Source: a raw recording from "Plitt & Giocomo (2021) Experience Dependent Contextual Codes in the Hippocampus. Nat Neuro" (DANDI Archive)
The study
The authors image hippocampal CA1 in head-fixed mice running virtual linear tracks whose appearance is blended between two extremes (morph 0 and 1), and ask how prior experience shapes the way CA1 represents position and context. Rare morph mice trained largely on the extremes; frequent morph mice saw all morphs equally often.

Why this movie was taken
It is one excerpt of many sessions, not chosen for its content. Awake male F1 (CaMKII-cre, frequent morph group); two-photon imaging through a cannula of the CA1 pyramidal layer, GCaMP6f in excitatory neurons (brighter as calcium rises). Left: fluorescence. Right: same field, rise above each pixel's clip median divided by local noise; active cells are bright spots, fine speckle is noise. 140 frames over 44.95 s, about 0.32 s apart, each averaging 5 raw frames, then aligned and smoothed over neighbouring frames, so fast events are blurred. Lap 88 (morph 1) ends at 0.1 s; laps 89 (0.5) 2.8-18.7 s, 90 (0.5) 21.3-32.1 s, 91 (0.75) from 43.3 s. Reward 9.1 s (298 cm); licking 9.0-14.0 s; nearly stationary about 10-14 s, otherwise mostly running. Scale not recorded; orientation may be rotated or mirrored.

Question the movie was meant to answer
Which CA1 cells become active, when and where in the field, and how does this relate to track position, morph, running and reward?

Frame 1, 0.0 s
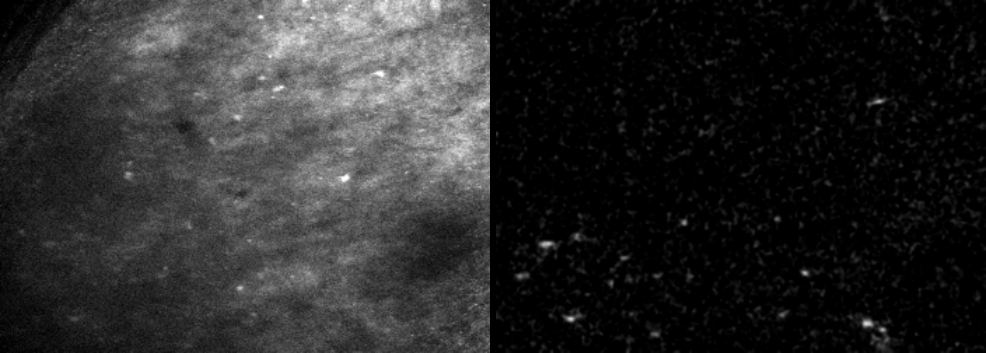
The field is a sheet of CA1 pyramidal cells, the hippocampal output neurons, which combine input from CA3 and entorhinal cortex while local interneurons restrain their firing. Many act as place cells in such tasks: each fires over a limited stretch of track and is otherwise nearly silent, so a traversal recruits a changing sequence of small groups. When a cell fires a burst, calcium enters and GCaMP6f brightens within a few hundred milliseconds or less, then fades more slowly, so the signal trails the spikes. The experiment asks whether these groups shift gradually or switch as the track is blended between its two extremes.

Now, as the morph 1 lap ends, CA1 is sparsely active: about ten compact, probably somatic spots stand above the noise, half a dozen of them clearly, mostly in the dimmer part of the field, with one isolated in the brighter part. Active cells lie among quiet ones, and some neighbours are active together, but one frame cannot show whether they share a place field. The brightest bodies in the fluorescence are not elevated over their own medians, so they probably have high resting signal rather than a current transient. The dark patches are probably vessels or tissue outside the cell layer. Whether today's active cells encode track end, morph or running needs later laps.

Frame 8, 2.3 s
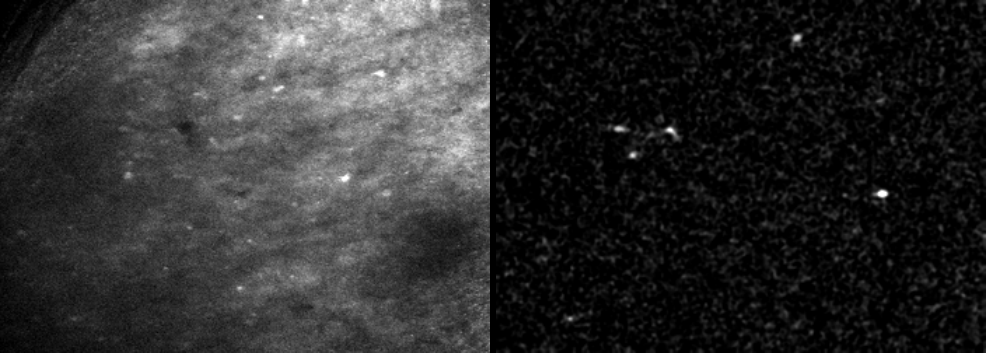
CA1 has replaced one small active group with another in about two seconds, in the gap between laps. Most cells active at track end fade over roughly the first second. The isolated cell in the brighter tissue instead holds its signal until about 1.9 s and only then drops, so it probably kept firing well into the gap. One early cell in the dimmer part brightens again at 1.6 s before fading, so it probably fired again. From 0.6 to 1.6 s new cells rise in turn. One peaks at 1.0-1.3 s and is gone by 1.9 s, and a different cell in the same upper tissue appears at 2.3 s. A cell just above the large dark patch becomes the strongest, with its signal still high at 2.3 s.

In another cluster, calcium also rises along a thin curved process, later brightest at its far end. This may be a dendrite invaded by back-propagating spikes, or a separate branch or cell.

This turnover fits sequential firing, but with no track being traversed it could reflect running, which continues at 30-40 cm/s, elapsed time or the changing visual scene. Repeats at later lap gaps would distinguish these from chance.

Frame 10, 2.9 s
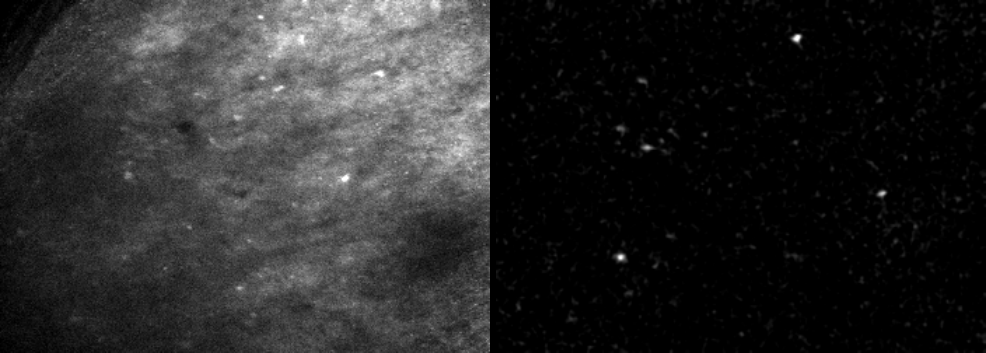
CA1 keeps handing activity from one small group of cells to another as the mouse enters the morph 0.5 lap at 2.8 s. The cell beside the large dark patch declines over about 0.6 s, as expected if it has stopped bursting and calcium is being cleared. Meanwhile a cell in the brighter tissue climbs by 2.6 s and stays high, and another in the dim part goes from barely detectable at 2.6 s to one of the strongest by 2.9 s.

In the cluster, the small lower body fades before the curved process, and a new elongated spot appears between them at 2.9 s. These staggered time courses favour several cells or branches over one neuron filling with calcium together.

The late riser may respond to the track start, but its first hint precedes lap onset and smoothing blurs the timing. The brighter-tissue cell clearly began in the gap. The next morph 0.5 entry, at 21.3 s, can test whether either repeats.

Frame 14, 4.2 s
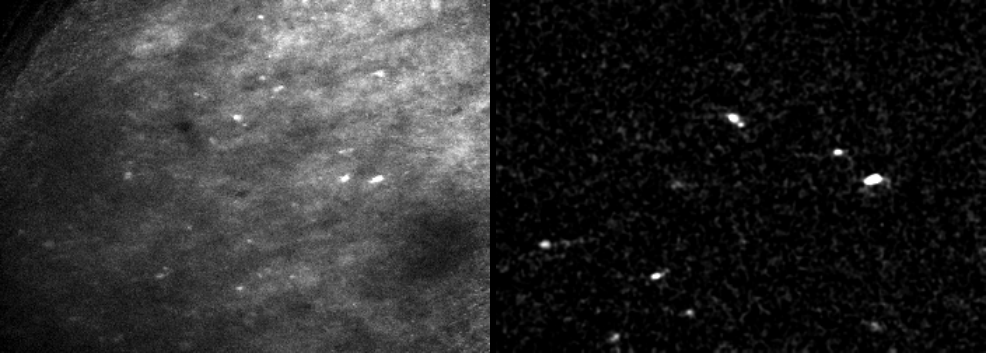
CA1 has now recruited a stronger group, 0.4-1.4 s into the morph 0.5 lap, as the lap-entry cells drop out by 3.6 s. The dominant new cell goes from faint at 3.2 s to intense by 3.6 s and stays high, probably because it fired a strong or sustained burst. It stands out even in the raw fluorescence, beside a persistently bright body that does not rise, so the two are regulated separately.

Recruitment is staggered: one cell peaks near 3.6 s and has almost faded by 4.2 s, while the cell just below it begins at 3.6 s and is still strong. Another shows a thin tail at 3.6-3.9 s that fades before the body. This is probably a dendrite, whose small volume clears calcium faster.

These are candidate early-track place cells, though renewed running or the new scene could also drive them. Lap 90, also morph 0.5, offers the test, matched by position rather than time.

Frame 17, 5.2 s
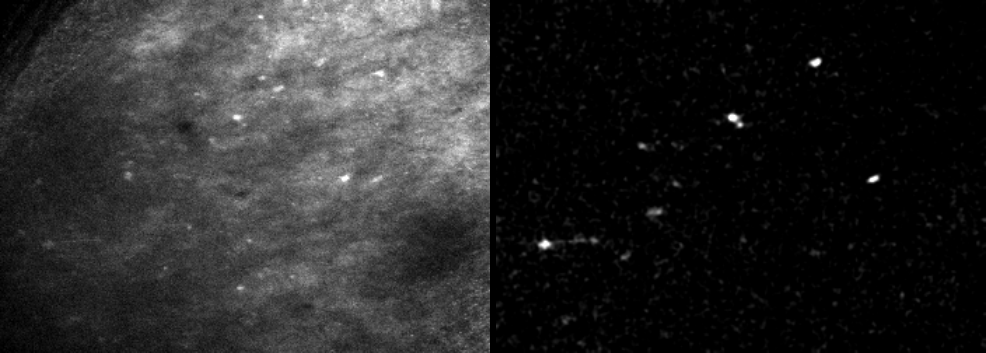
CA1 hands over again as the mouse moves 1.4-2.4 s into the morph 0.5 lap, but this time some cells stay on. The dominant cell shrinks back steadily through 5.2 s, also dimming in the raw fluorescence, so its burst has probably ended and calcium is being cleared. Its upper neighbour is nearly gone by 4.9 s, and several cells in the dim part fade too. Meanwhile a cell in the brighter tissue, undetectable at 4.5 s, appears by 4.9 s and is strong by 5.2 s; a weaker one rises in the dim part.

The close pair stays bright throughout, suggesting continued firing, either by two cells or by a soma and its dendrite.

A dim-part cell strengthens by 4.5 s along with a long, straight process, visible even in the raw fluorescence. The process weakens by 5.2 s while the body stays bright, supporting faster dendritic clearance. It is probably a dendrite invaded by back-propagating spikes, though local dendritic calcium entry could contribute.

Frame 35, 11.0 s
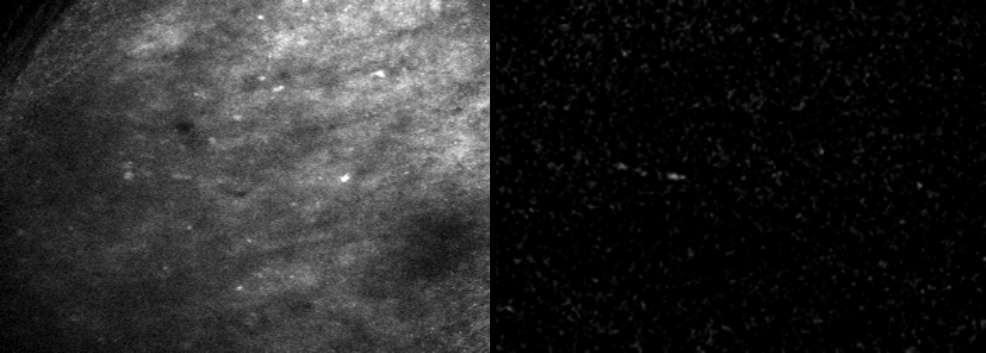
CA1 carries its handover down the track, widens briefly, then goes almost silent as the mouse stops around reward. The early dominant cell and its brighter-tissue companion are lost by 6.1 s, when a new cell with a thin tail appears and stays active through 7.1 s. The close pair outlasts them: its smaller member weakens first, while the larger holds to about 7.4 s and nearly fades by 9.1 s, suggesting a broader firing field or repeated bursts.

At 7.1-7.8 s, roughly 220-260 cm along the track, more than a dozen sites are active, including a cluster of four neighbours in the dim part. This is the broadest activity of the approach to reward, although speckle also rises on that side, so a slight focus change may add weak sites.

Activity then shifts toward the lower field edge, where two cells are strong at 9.1 s, as reward arrives. One was already active at 8.1 s, so it may signal position or reward approach rather than delivery.

By 10.0 s only its residue remains, as speed falls to about 1 cm/s. Slowing probably removes the running-related drive that supports place firing; immobile CA1 often shows brief sharp-wave ripples, whose sparse spikes could escape this averaged signal. A weak elongated structure at 11.0 s may be a dendrite or narrow cell body.

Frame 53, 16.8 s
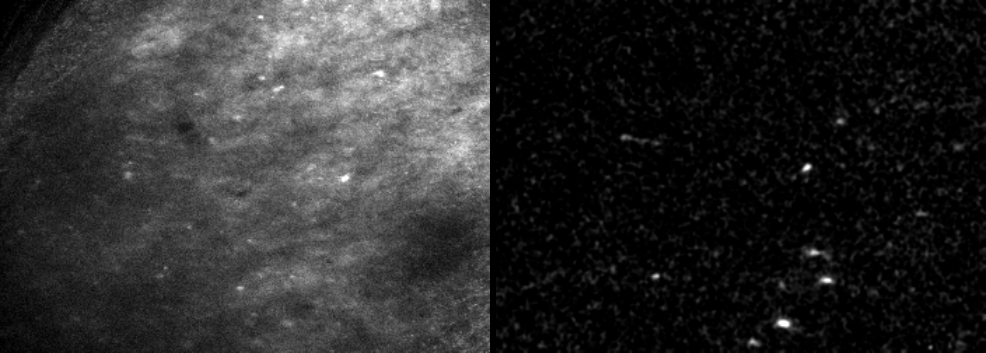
CA1 does not stay silent while the mouse is still: a distinct group in the dim part of the field fires during the stop, then a different population takes over as running resumes. A faint process at 12.0 s becomes a bright body with a long, straight process by 12.9 s, alongside a second active cell. The first declines by 13.9 s, while the second stays strong until about 14.2 s, almost to the end of the stop. A third body with a process peaks at 13.9 s, so their staggered timing argues against a focus shift alone. The processes, roughly parallel, are probably dendrites carrying calcium during bursts. Ripple-associated firing, reward or consummatory licking could drive this; the rise lasts too long for a single ripple of about 0.1 s.

As licking ends at 14.0 s and running restarts, a cell at the lower edge rises from 14.6 s, and two in the brighter tissue become strong between 15.2 and 15.5 s, when CA1 reaches its broadest activity of this lap. By 16.8 s one of these has weakened, and the lower-edge cell has yielded to a close neighbour. The neighbour already fired on the approach to reward at 6.8-8.1 s, so it cannot have a single field on this lap. The turnover fits late-track place sequences, but restarting itself could recruit some of these cells.

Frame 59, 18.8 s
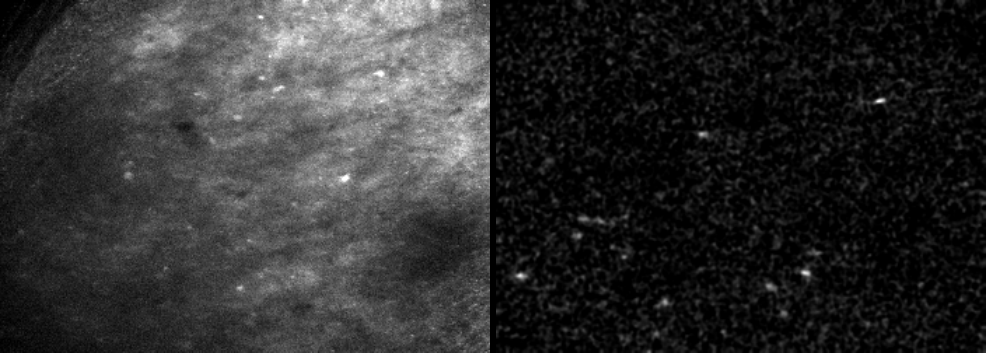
CA1 carries its turnover to the end of the morph 0.5 lap and there brings back the group that ended the morph 1 lap. The lower-edge cell and its brighter-tissue neighbours from 16.8 s fade by about 17.8 s. Meanwhile a cell in the lower central field surges at 17.1 s with a thin tail that is gone by 17.5 s while the body stays strong, again suggesting fast clearance from a dendrite. A cell just below it starts at 17.1 s, recovers slightly at 18.4 s and outlasts it, so the two probably fire independently.

Across the dim part, a cell jumps from barely detectable at 17.1 s to strong by 17.5 s, then decays over about a second, consistent with a burst followed by calcium clearance.

By 18.8 s an isolated brighter-tissue cell and several dim-part cells are lit together. Nine sites active here match those at 0.0-0.3 s, including the isolated cell; fewer than one would be expected by chance. Some began a second or more before the general noise rose, so focus alone cannot explain the match. These are therefore probably the same neurons, recruited at track end under both morph 1 and morph 0.5, by the end of the track, its cues or the coming transition rather than by one morph.

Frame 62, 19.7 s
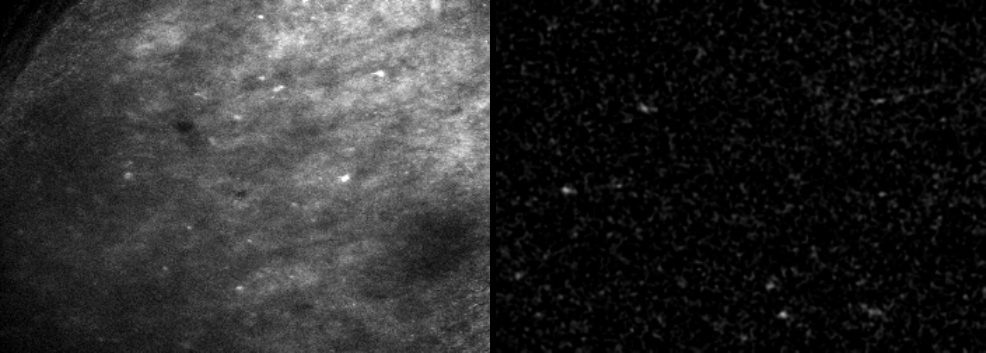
CA1 keeps turning over in the gap after the morph 0.5 lap, then grows quieter, with only a few weak cells left about a second after lap end. The strong cell at 18.8 s in the dim part fades through 19.1 s, just as a neighbour surges, holds through 19.4 s and falls sharply by 19.7 s: probably a brief burst, then calcium clearance. A smaller cell just below it stays active throughout with little change, so these neighbours probably receive different drive.

The isolated brighter-tissue cell stays strong until 19.4 s and has almost faded by 19.7 s. It is the same site that outlasted lap 88, where it held for nearly two seconds against about one here. It therefore marks the end of both a morph 1 and a morph 0.5 lap, and its firing runs on after the track is gone.

Meanwhile another cell in the upper field rises by 19.4 s, and one in the dim part appears at 19.7 s. This second gap again shows staggered recruitment without track traversal, so position alone cannot explain all the turnover.

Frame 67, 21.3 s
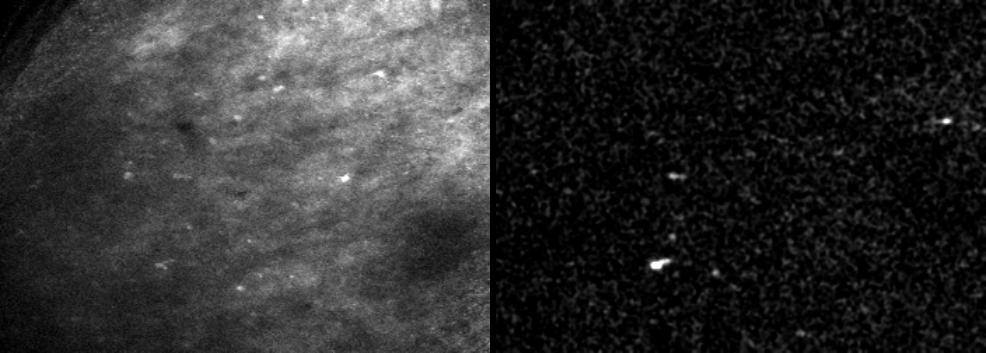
CA1 rebuilds a small active group in the second half of the gap, so firing is already under way when the next morph 0.5 lap starts at 21.3 s. The earlier gap cells are mostly lost by 20.4 s. A compact dim-part cell then appears, peaks around 20.4-20.7 s and has nearly faded by 21.3 s, as expected of a short burst followed by calcium clearance.

Just beside it, a body with a short process rises from faint at 20.4 s to the strongest signal by 20.7 s and stays high, also showing in the raw fluorescence. Unlike the earlier fast-fading tails, this process stays bright with its body, suggesting continued bursting or a second adjoining cell.

A brighter-tissue cell is strong from 20.4 s, and an elongated dim-part spot strengthens at lap onset. None of these is a cell that fired at the lap 89 entry: the brighter-tissue cell then was elsewhere and is silent now, as is the late dim-part riser. Which cells precede a lap start is therefore not fixed. The preceding lap's morph, time in the gap or chance variation could decide it.

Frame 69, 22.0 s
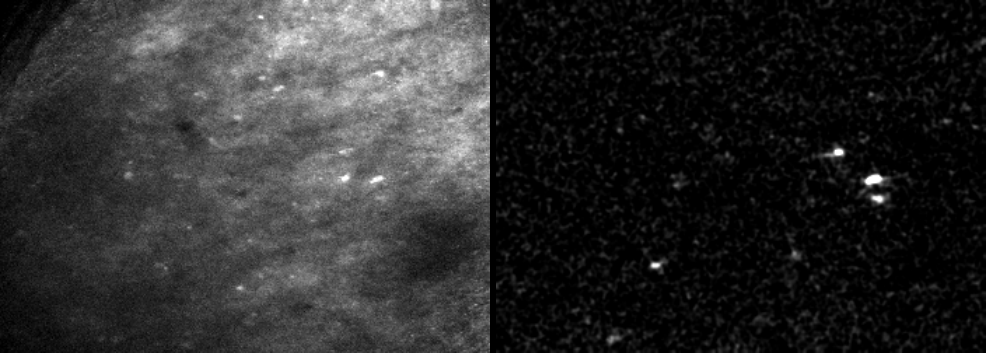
CA1 switches abruptly to a new early-lap group within 0.4-0.7 s of entering the second morph 0.5 lap, and part of that group is a repeat. Three cells close together rise from little signal at 21.3 s. The strongest is clear by 21.7 s and intense by 22.0 s, including in the raw fluorescence, beside the persistently bright body that again does not rise. Its site matches the dominant lap 89 cell exactly, and the upper cell, with its thin tail, matches that cell's upper neighbour. Both are therefore probably the same neurons, recruited within about the first 40 cm of track on each lap. Early-track place fields fit, but start-related visual cues or running could also recur, and two laps of one morph cannot test context.

The neighbour just below lags and has no clear counterpart early in lap 89, so recruitment varies from lap to lap even at one morph.

The brighter-tissue entry cell has almost faded. The dim-part body loses its process before its own signal, which now favours a fast-clearing dendrite over the second cell considered earlier.

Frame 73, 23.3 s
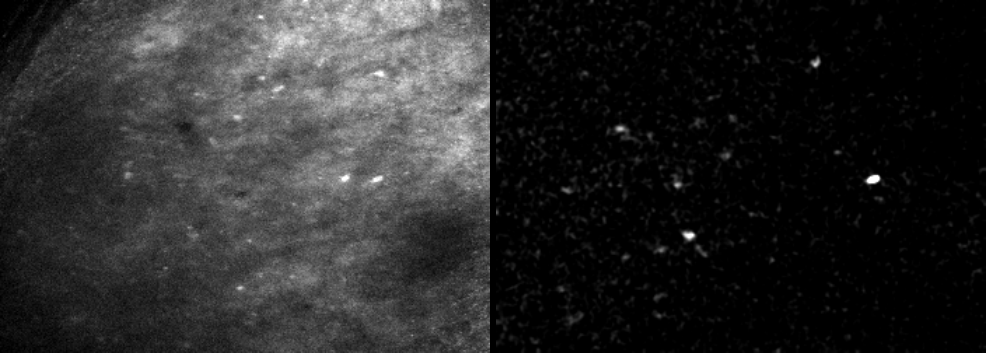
CA1 lets the early-lap group go cell by cell, 0.7-2.0 s into the second morph 0.5 lap, and begins recruiting the next, partly with the same neurons as on lap 89. The dominant cell stays intense through 22.6 s, then shrinks only slightly by 23.3 s, so it probably fired a longer or stronger burst than its companions. The lower neighbour weakens from 22.6 s and the upper cell is nearly gone by 23.3 s. The upper cell's tail is lost by 22.6 s while its body is still strong, again favouring a fast-clearing dendrite. A small brighter-tissue cell rises and fades within about a second, suggesting a brief burst.

By 23.3 s a brighter-tissue cell has appeared at the very site of one from lap 89. On both laps it emerged about two seconds after entry, near 108 cm. A dim-part cell that peaked near 90 cm on lap 89 also peaks there now. Place firing predicts this, though matched speeds make time since entry an equal account.

The repeat is partial. The dim-part cell that jumps to strong by 23.3 s, with a faint process, is not lap 89's process-bearing cell, and the close pair, among the brightest then, is only weak now.

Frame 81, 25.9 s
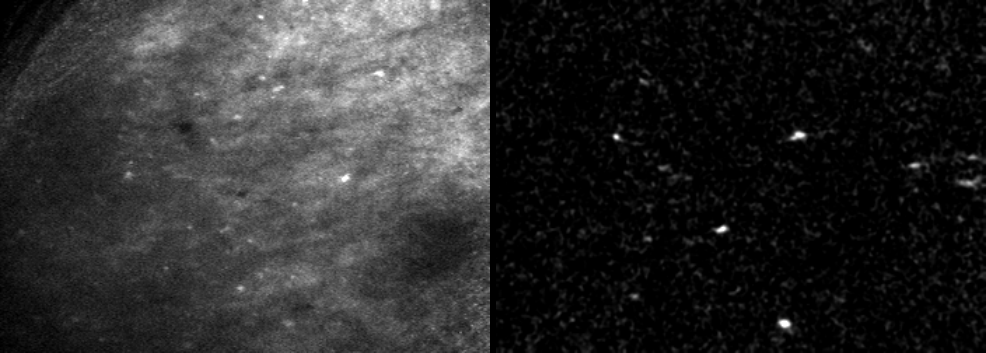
CA1 passes activity through a narrow bottleneck 2.0-4.6 s into the second morph 0.5 lap, then recruits a new, more widely scattered group. The dominant early cell dims slowly at 23.6 s and is faint by 24.3 s, as the dim-part and brighter-tissue cells also fade.

Meanwhile a dim-part body and the forked structure beside it go from faint at 23.6 s to intense by 24.3 s, both showing in the raw fluorescence. The fork weakens first while the body stays bright at 24.9 s, which fits a soma with fast-clearing dendrites, though adjoining cells could do the same.

Few other cells are active at 24.6-24.9 s. From 25.2 s a brighter-tissue and a lower-edge cell rise, joined by a central one at 25.5 s, and all stay bright at 25.9 s. The lower-edge cell is not one of the two that were strong at reward on lap 89. It matches the one that fired just before, at about 210-270 cm, and it now starts near 200 cm. With no reward logged here, position explains it better than delivery. It also fired at 370-390 cm after the lap 89 stop, so a single place field is not enough.

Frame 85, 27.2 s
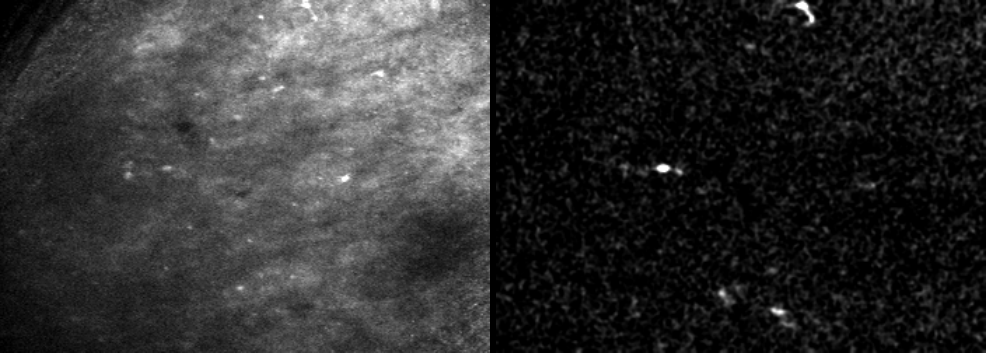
CA1 replaces its mid-lap group within about a second, 4.6-5.9 s into the second morph 0.5 lap. The three cells that were strong together at 25.9 s do not fade in step. The brighter-tissue cell is almost lost by 26.8 s, the central one too, and the lower-edge cell lasts slightly longer, so their bursts probably ended at different times.

The dim-part body that fired at 24.3 s fires again: almost faded at 25.9 s, it is intense by 26.5 s and holds through 27.2 s. The branch beside it lights again too, peaks at 26.8 s and weakens at 27.2 s while the body stays bright. This second shared rise and earlier fade strengthens the case for a fast-clearing dendrite of that cell.

At the upper edge, a body with a curved process lights up by 26.5 s, also in the raw fluorescence. The process stays bright with the body, so sustained bursting is probably still feeding calcium into a dendrite.

As the lower-edge cell fades, a close neighbour takes over by 27.2 s, suggesting adjacent but offset firing fields. With the mouse running at about 36 cm/s, continuing place-field succession fits, though raised noise at 27.2 s makes the weakest sites uncertain.

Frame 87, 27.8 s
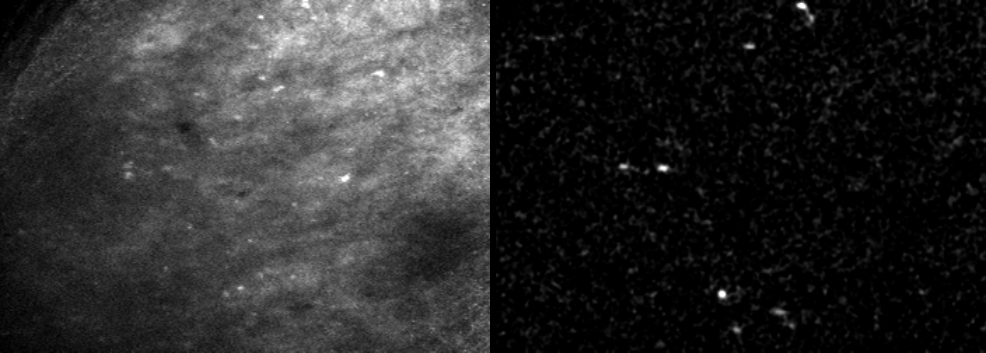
CA1 continues its handover 5.9-6.5 s into the second morph 0.5 lap, with one cell near the lower edge becoming the strongest newcomer as the previous group declines. Its signal goes from weak and diffuse at 27.2 s to compact and intense by 27.5 s, then holds, and a small spot appears at that site in the raw fluorescence, as expected of a fresh burst. The lower-edge neighbour that had just taken over is already fading at 27.8 s, so its firing was probably brief.

The dim-part cell shrinks steadily. The segment on one side of it is lost by 27.5 s, before the body, which fits a fast-clearing dendrite. The segment on the other side strengthens as the body fades, so it is more likely a separate cell than a dendrite of that neuron.

At the upper edge, the curved process and body now weaken together, the process more, suggesting that the sustained bursting has ended. A smaller upper-field cell rises meanwhile.

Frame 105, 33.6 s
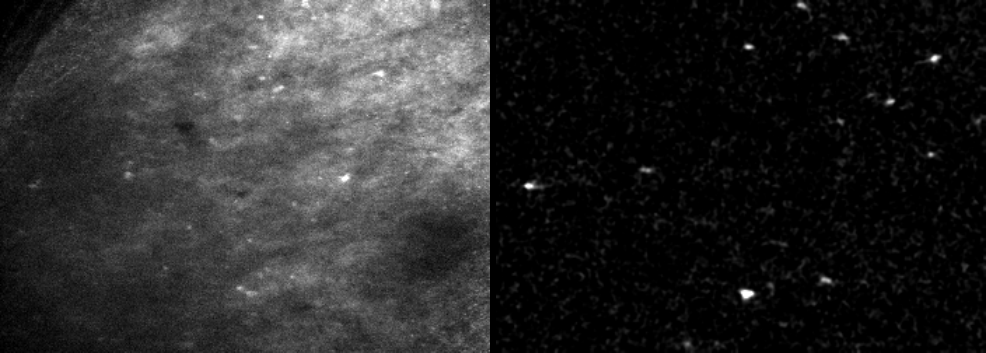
CA1 thins out toward the end of the morph 0.5 lap, then recruits a broader group in the gap. The lower-edge cell gives way by 28.8 s to another lower cell and an intense dim-part cell, which has largely decayed by 30.7 s. The segment that had been strengthening peaks at 29.4-29.8 s as its supposed parent body fades out, supporting a separate cell. A cell at the edge of the large dark patch peaks at 29.8-30.1 s, over the stretch (about 350-390 cm) where the same site fired weakly on lap 89.

By 30.7-31.7 s little remains. Slowing does not explain this, as the mouse averages about 40 cm/s. A dimmer background may hide weak cells, but the track-end group seen on the two previous laps is absent: none of its nine sites lights at this lap's end. This lap shares lap 89's morph but had no reward or stop, so outcome may matter more than appearance; chance variation remains possible.

By 32.7 s, after lap end, three brighter-tissue bodies with tails appear, and the middle one stays strongest at 33.6 s. One dim-part cell that surged just after lap 89 returns at 32.7 s.

Two upper-field sites active at 27.8 s light up again at 33.6 s, so a single place field cannot explain them.

